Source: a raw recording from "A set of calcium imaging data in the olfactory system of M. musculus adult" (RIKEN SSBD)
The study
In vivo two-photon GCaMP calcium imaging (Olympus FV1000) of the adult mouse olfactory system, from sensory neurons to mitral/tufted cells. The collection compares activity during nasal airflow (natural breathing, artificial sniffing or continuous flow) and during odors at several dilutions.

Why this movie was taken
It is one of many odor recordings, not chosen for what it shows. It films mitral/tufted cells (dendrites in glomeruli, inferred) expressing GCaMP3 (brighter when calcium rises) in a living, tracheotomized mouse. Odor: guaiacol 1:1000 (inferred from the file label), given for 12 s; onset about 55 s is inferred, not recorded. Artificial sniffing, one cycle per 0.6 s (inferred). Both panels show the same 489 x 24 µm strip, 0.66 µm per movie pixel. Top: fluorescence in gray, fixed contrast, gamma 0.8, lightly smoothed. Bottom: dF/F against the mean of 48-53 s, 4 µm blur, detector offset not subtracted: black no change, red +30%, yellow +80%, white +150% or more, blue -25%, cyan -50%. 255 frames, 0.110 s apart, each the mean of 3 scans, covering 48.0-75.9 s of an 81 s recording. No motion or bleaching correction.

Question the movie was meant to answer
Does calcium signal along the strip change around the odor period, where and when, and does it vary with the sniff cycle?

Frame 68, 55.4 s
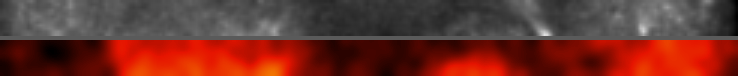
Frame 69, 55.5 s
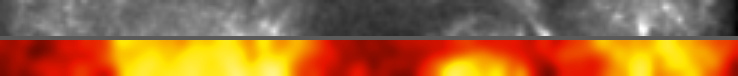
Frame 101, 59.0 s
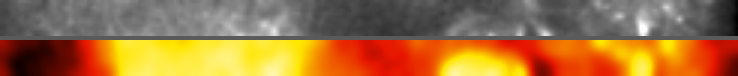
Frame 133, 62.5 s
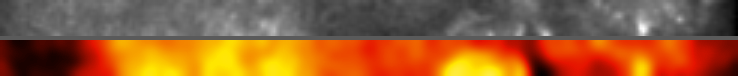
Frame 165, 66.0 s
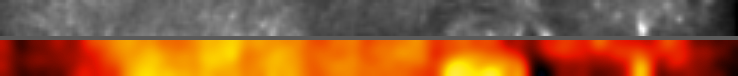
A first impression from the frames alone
A glomerulus-sized region switches to tonic, sniff-uncoupled activity during odor and then bursts for at least 8 s afterward. Seen: GCaMP3 climbs to about 40-55% during guaiacol with almost no 0.6 s rhythm, while both flanks pulse strongly. It is still near 50% at 67.9 s as the flanks collapse, stays 20-30% above rest, and bursts at about 69.5-70, 72.7 and 74 s with quiet flanks. Slow humps at about 59.9 and 66.0-66.2 s suggest that irregular bursting already runs under the plateau. Slow clearance cannot cause renewed rises, and stray light should carry the neighbours' pulses. Inference: prolonged glutamate, recurrent external tufted excitation or a bistable glomerular network could convert phasic input into a lasting state. My summary reports similar after-activity in three repeats, but there is no blank trial.

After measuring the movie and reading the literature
One glomerulus-sized patch stays active after odor
In one spot of a mouse's smell center, a patch about 70 micrometers wide follows the sniffs much less than its strongly responding neighbors during a 12-second odor, and in 4 of 4 repeats stays active in uneven waves for about 8 seconds after the odor appears to end, for a cause not tested here.

What could not be tested: there is no blank trial, other odor or image of sensory terminals, and depth was not measured directly. The cause is therefore open. The count is one patch, one field, one odor, four trials.

During 12 s of guaiacol, most of this strip behaves as expected of mitral/tufted neuropil: calcium jumps at onset, pulses every 0.6 s and collapses when the odor ends. One patch about 70 um wide, dim at rest, does otherwise in 4 of 4 trials. It rises with nearly the same onset and holds an uneven plateau whose sniff rhythm is 7-11% of its rise, against 15-42% elsewhere, and part of that may be neighbours' light. After odor it keeps 50-83% of its rise to the end of the excerpt, against 0-14% in the three strongly pulsing regions. Its lowest smoothed post-odor value exceeds its highest pre-odor value in 4 of 4, and it rises again: no falling curve fits it, while one fits the small patch nearby. Its halves move together (r 0.96-0.98).

Several measurements narrow this. The oblique dendrite keeps 43-59% of a much smaller rise and tissue above the small patch 22-32%, so the patch is the strongest case of persistence, not the only one. After odor no sniff rhythm was detected in it, but injected tests show that one below about 0.08 dF/F (0.12 in trial 13) would be missed. Small coherent slow fluctuations already exist before odor, so bursting is amplified rather than created. Burst timing does not repeat, shows no significant sniff phase in 16 peaks, and has no agreed rhythm. Two trials decline. Single trials show correlations with other regions or tiny shifts, without consistent sign.

Stray light, indicator decay and sideways motion do not explain the after-state: it survives spill subtraction, and other regions account for no more of it than chance shifts do. Averaging three scans cannot confine a slow signal to one patch.

I favour a persistent state sustained within the bulb (about 50%), inferred only. Prolonged sensory drive from retained guaiacol is nearly as likely (about 40%); tonic, respiration-free glutamate input and slow return after offset are published in PMC8059884, the nearest paper I opened. 'Bistable' is untested.

Persistent odor-induced mitral discharge and an odor afterimage are already titles in print, unread here. What is left, as far as I could read, is renewed, patch-wide calcium rises after odor beside sniff-locked regions. I call it a new case of a known kind. The source paper's figures could not be seen.

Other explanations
Prolonged sensory drive (about 40%): guaiacol retained in mucus keeps high-affinity receptors active, saturated enough to lose sniff modulation. For: tonic glutamate input without respiratory coupling is published, as are prolonged increases returning slowly to baseline. Against: renewed peaks are irregular and differ between trials, and sniff rhythm does not visibly return as the level falls; the test would miss rhythm below about 0.05-0.12 dF/F. Not excluded.
Slow GCaMP3 or glutamate clearance alone (under 3%): M is far from any never-rising curve in 4 of 4.
Neuropil or scattered light (under 3% for the after-state; up to about half of the odor plateau): L, P and Rt are near baseline after odor and spill-corrected M persists.
Motion or focus (about 4%): sideways shift is tiny and sharpness correlates with M with mixed sign, but depth was not measured directly and sharpness differs 4-8% before and after odor.
Spontaneous slow activity unrelated to odor (under 3% for the elevation, 4 of 4 non-overlapping; larger for the bursts, which may be spontaneous activity on a raised level).
Different sniff phases averaging out among cells (about 15% for the weak rhythm): not tested at cell level; does not explain persistence.

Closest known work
Nearest opened: PMC8059884 (eNeuro 2021; passages opened). Same: in mouse glomeruli, tonic glutamate signals without respiratory modulation beside respiration-coupled ones for the same odor; prolonged increases returning slowly to baseline after offset. Left as new: calcium in M/T dendrites that rises again after odor, coherently over one patch. No renewed post-odor bursts appear in the passages read.
Probably nearer but not opened: Matsumoto et al. 2009, J Neurophysiol, 'Odor-induced persistent discharge of mitral cells in the mouse olfactory bulb' (title; cited in PMC4684409 as in vivo persistent activity of main-bulb mitral cells), and PMC3761593, Patterson et al. 2013, odor 'afterimage' (not in the open collection). Persistence after odor is therefore known; whether they report the glomerulus-wide or sniff-weak form is unchecked.
PMC6175855 (opened): a few mitral signals outlast optogenetic drive of one glomerulus; neuropil follows the stimulus.
PMC4684409 (opened): persistent firing after brief stimulus, accessory bulb.
PMC7244196 (opened): glomerulus-specific infra-slow calcium activity at rest, accessory bulb.
PMC4254087 (opened): mitral bursts over 100 s, asynchronous between neighbours.
PMC3578271 (opened): transient OFF responses in juxtaglomerular cells.

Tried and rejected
Could the processing make it? Each frame averages 3 scans and shows 9 frames/s; this smooths but keeps the 1.66 Hz rhythm, visible in the other regions. Aliased heartbeat is possible in principle but should not be confined to one patch. Colour scaling and the unknown offset change amplitude, not timing. The strip shows 24 um in one direction, so M may be part of a larger structure, and the excerpt ends at 75.9 s of 81 s, so duration is a lower bound.
Regressing five other regions out of post-odor M: slow SD falls from 0.087-0.151 to 0.067-0.120; R2 0.37-0.43 is within the shift null in 4 of 4 (95% limits 0.49-0.76).
Against or inconclusive: M correlates with other regions in single trials (Rt 0.56 in trial 15, P -0.49 in 13, L0 -0.53 in 14), and with sideways shift at -0.58 in 15 and 0.39 in 13, for shifts under 0.1 um. Burst times do not repeat between trials (r -0.24 to 0.45). Burst phase to sniff is not significant (R 0.38, p about 0.10, n = 16). Intervals (mean 1.34 s, CV 0.24, n = 12) are biased by filtering and spectral peaks vary (0.16-0.59 Hz), so no rhythm is claimed. The left edge strip fluctuates too but agrees poorly with M (r -0.24 to 0.48). Trials 11 and 15 decline after odor by 0.034 and 0.033 per s.

